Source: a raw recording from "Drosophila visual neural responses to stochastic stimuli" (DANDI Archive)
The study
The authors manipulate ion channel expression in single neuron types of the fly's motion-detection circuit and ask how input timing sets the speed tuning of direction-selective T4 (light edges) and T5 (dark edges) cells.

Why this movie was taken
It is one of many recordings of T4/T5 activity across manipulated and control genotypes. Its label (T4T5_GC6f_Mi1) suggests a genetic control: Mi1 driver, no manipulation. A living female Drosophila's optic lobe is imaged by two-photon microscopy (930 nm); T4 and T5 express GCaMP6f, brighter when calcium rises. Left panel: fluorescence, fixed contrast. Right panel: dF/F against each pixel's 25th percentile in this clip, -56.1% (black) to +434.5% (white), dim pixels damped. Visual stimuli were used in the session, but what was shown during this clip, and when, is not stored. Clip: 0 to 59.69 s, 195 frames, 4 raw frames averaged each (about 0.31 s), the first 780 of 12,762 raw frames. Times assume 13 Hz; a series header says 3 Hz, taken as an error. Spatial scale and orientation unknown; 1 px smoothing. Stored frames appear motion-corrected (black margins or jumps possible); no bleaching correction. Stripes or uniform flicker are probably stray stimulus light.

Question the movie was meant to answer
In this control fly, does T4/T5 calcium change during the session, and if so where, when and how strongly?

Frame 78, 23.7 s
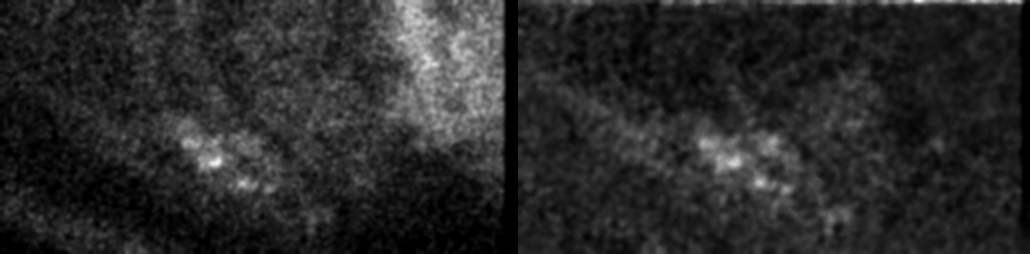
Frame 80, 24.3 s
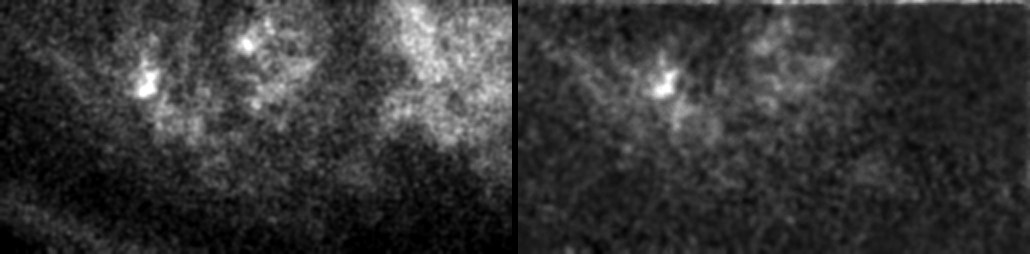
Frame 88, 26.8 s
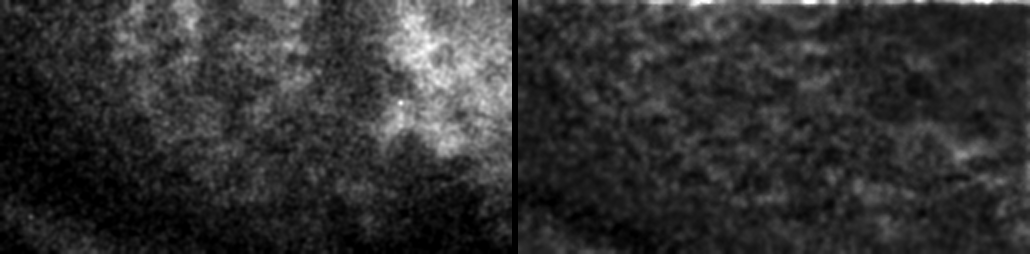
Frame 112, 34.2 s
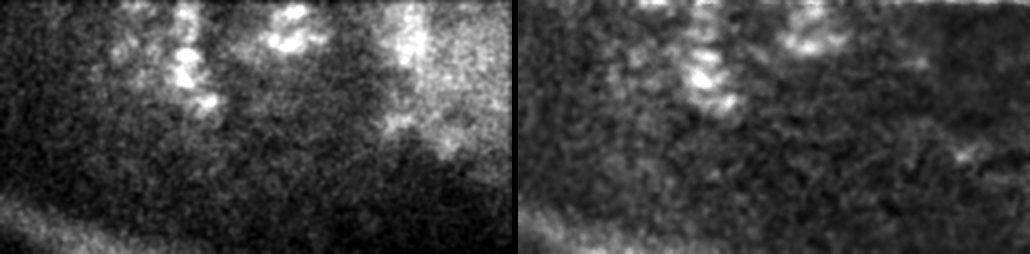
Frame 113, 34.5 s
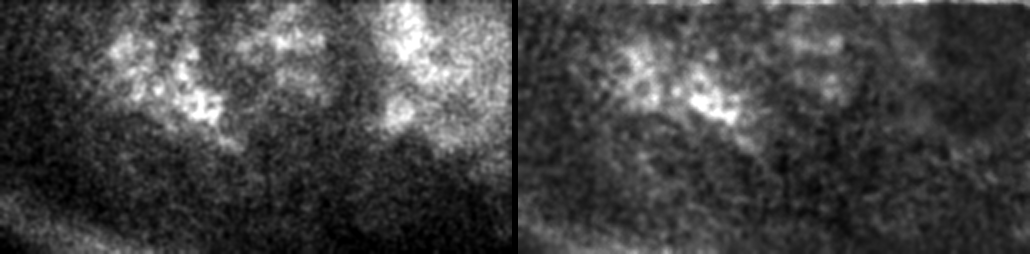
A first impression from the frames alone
A third compartment may respond only to the presumed dark edges, the opposite of the marginal strip. Seen: during the second wave (23.7 and 24.3 s) a faint diagonal band appears on the outer side of the main active zone in raw signal and dF/F. A similar streak accompanies the fourth wave (46.5 and 47.1 s). In the sampled frames of the first and third waves I see no equally clear band there, while the strip beyond it brightens strongly. Background glow falls after waves two and four and rises after one and three. Inference: the strip could carry ON-driven T4 processes and the band OFF-driven T5 processes or fibres. The notes mention the streaks but do not link them to edge polarity. The band is weak, and the polarity is inferred from stray light.

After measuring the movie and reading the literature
Separate fly fibres for light and dark edges
In one fly's optic lobe, a dim band of tissue stood out in both passes when the stimulus probably got darker and in neither of the two clear brightening passes, while a nearby strip did the reverse, as expected if the band carries dark-edge T5 cells and the strip light-edge T4 cells.

The decisive tests could not be run here: many repeats against a stimulus log, T4-only or T5-only drivers, and a z-stack. Measuring the same streak in two other flies was tried and did not confirm it.

T4 and T5 cells report moving light and dark edges. Their terminals share the lobula plate but their dendrites lie apart, T4 in medulla layer 10 and T5 in lobula layer 1. A plane that includes the surroundings of the lobula plate should show tissue favouring one polarity. The question was whether a faint diagonal band is such tissue.

The band is there. In the second and fourth waves it brightens by about 87 and 86 units, against 14 and 36 just outside it, with a sharp outer edge. In the first and third waves the same place brightens by 32 and 48, no more than its surround, and shows fine streaks crossing the region. Its contrast is thus +72 and +49 against -3 and +2; 34 windows without a wave never exceeded +0.8, and 48 ROI choices agreed. The marginal strip does the reverse.

Some measurements go the other way. A fifth, brightening wave gave +18, with a high value in an unshifted frame. Shifted frames outside waves carry about 12 units more contrast, so wave four is partly suspect; wave two is largely unshifted. Against the dark corner the band area brightens in every wave. 'Only' is therefore too strong: the count is two of two dark passes and one weak case in three light passes.

Glow from the lobula plate is unlikely, because it was as bright in waves without the band. Direction occurs once with and once without the band. Averaging four raw frames and smoothing by one pixel blur the band but cannot make it alternate; the clip holds only the first 6% of the session, which limits the count. The baseline-divided panel was not used for measurement.

This movie's own stray light barely fixes polarity. In all five other flies the background brightens at waves one and three and darkens at two and four, which implies the same protocol here without proving it. An ON-only corner strip recurs in three of three movies where it is visible.

The best reading is T5 neurites for the band and T4 dendrites for the strip, matching EM of the chiasm (PMC6797552). That identity is inferred. It is textbook anatomy and polarity; T5 dendrites have been recorded before. The source text could not be opened; its abstract does not mention it.

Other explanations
1. Band responds to both polarities, weaker or masked by crossing T4 fibres in light-edge waves: about 12%. For: rises of 18-54 against the dark corner and a contrast of +18 in wave 5. Against: no band contrast in waves 1 and 3 for any of 48 ROI choices.
2. Tissue shift or focus change: about 7%. For: contrast about 12 higher in shifted frames; waves 4 and 5 overlap shifts. Against: wave 2 is +72 with little shift; wave 4's contrast reaches 108 at frame 153 and falls to 51 at 156 with a similar margin.
3. Glow from the bright lobula plate: about 6%. For: the band adjoins it. Against: main-zone peaks are as large in waves 1 and 3 (388, 453) as in 2 and 4 (391, 405).
4. Stray light: about 1%; light falls when the band brightens.
5. Another labelled neurite type responding to darkening: about 4%; needs specific drivers.

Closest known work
Nearest opened: PMC6797552, EM of the second optic chiasm: T4 fibres in bundles to M10, T5 fibres and axons in sheets between Lo1 and lobula plate. Same geometry; no activity recorded. Left as new: at most, seeing activity in this arrangement in one plane.
PMC5582866 (opened): T4 dendrites in proximal medulla respond to increments, T5 dendrites in lobula to decrements (citing Maisak 2013). Same polarity rule; recordings in lobula plate terminals.
PMC8371135 (opened): records T5 dendrites in the lobula with GCaMP6f and states T5 responds to decrements. Different driver and stimuli.
PMC5047565 (opened): T4/T5 terminals in the lobula plate; no ON/OFF separation of neurites in the passages found.
From memory only, not opened: Maisak 2013 and Fisher 2015 imaged T4 and T5 processes in medulla and lobula.

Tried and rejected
Band ROI without an outer reference: rises in every wave, so does not isolate the band. Texture orientation: coherence 0.14-0.34, no-wave windows 0.15-0.20, only wave 4 stood out; not used. Whole-frame ON/OFF map correlations: uninformative. Straight-line ROIs on streaks in 15983082 and 15982629: not OFF-selective (15983082 streak ON 1.02, OFF 1.02, ON 0.98, OFF 0.39; 15982629 diagonal ON 2.0, OFF 0.02, ON 2.68, OFF 0.77), crossed by lobula plate activity, motion or stray light. Polarity from this movie's own dark corner: too weak; replaced by the other movies' background.

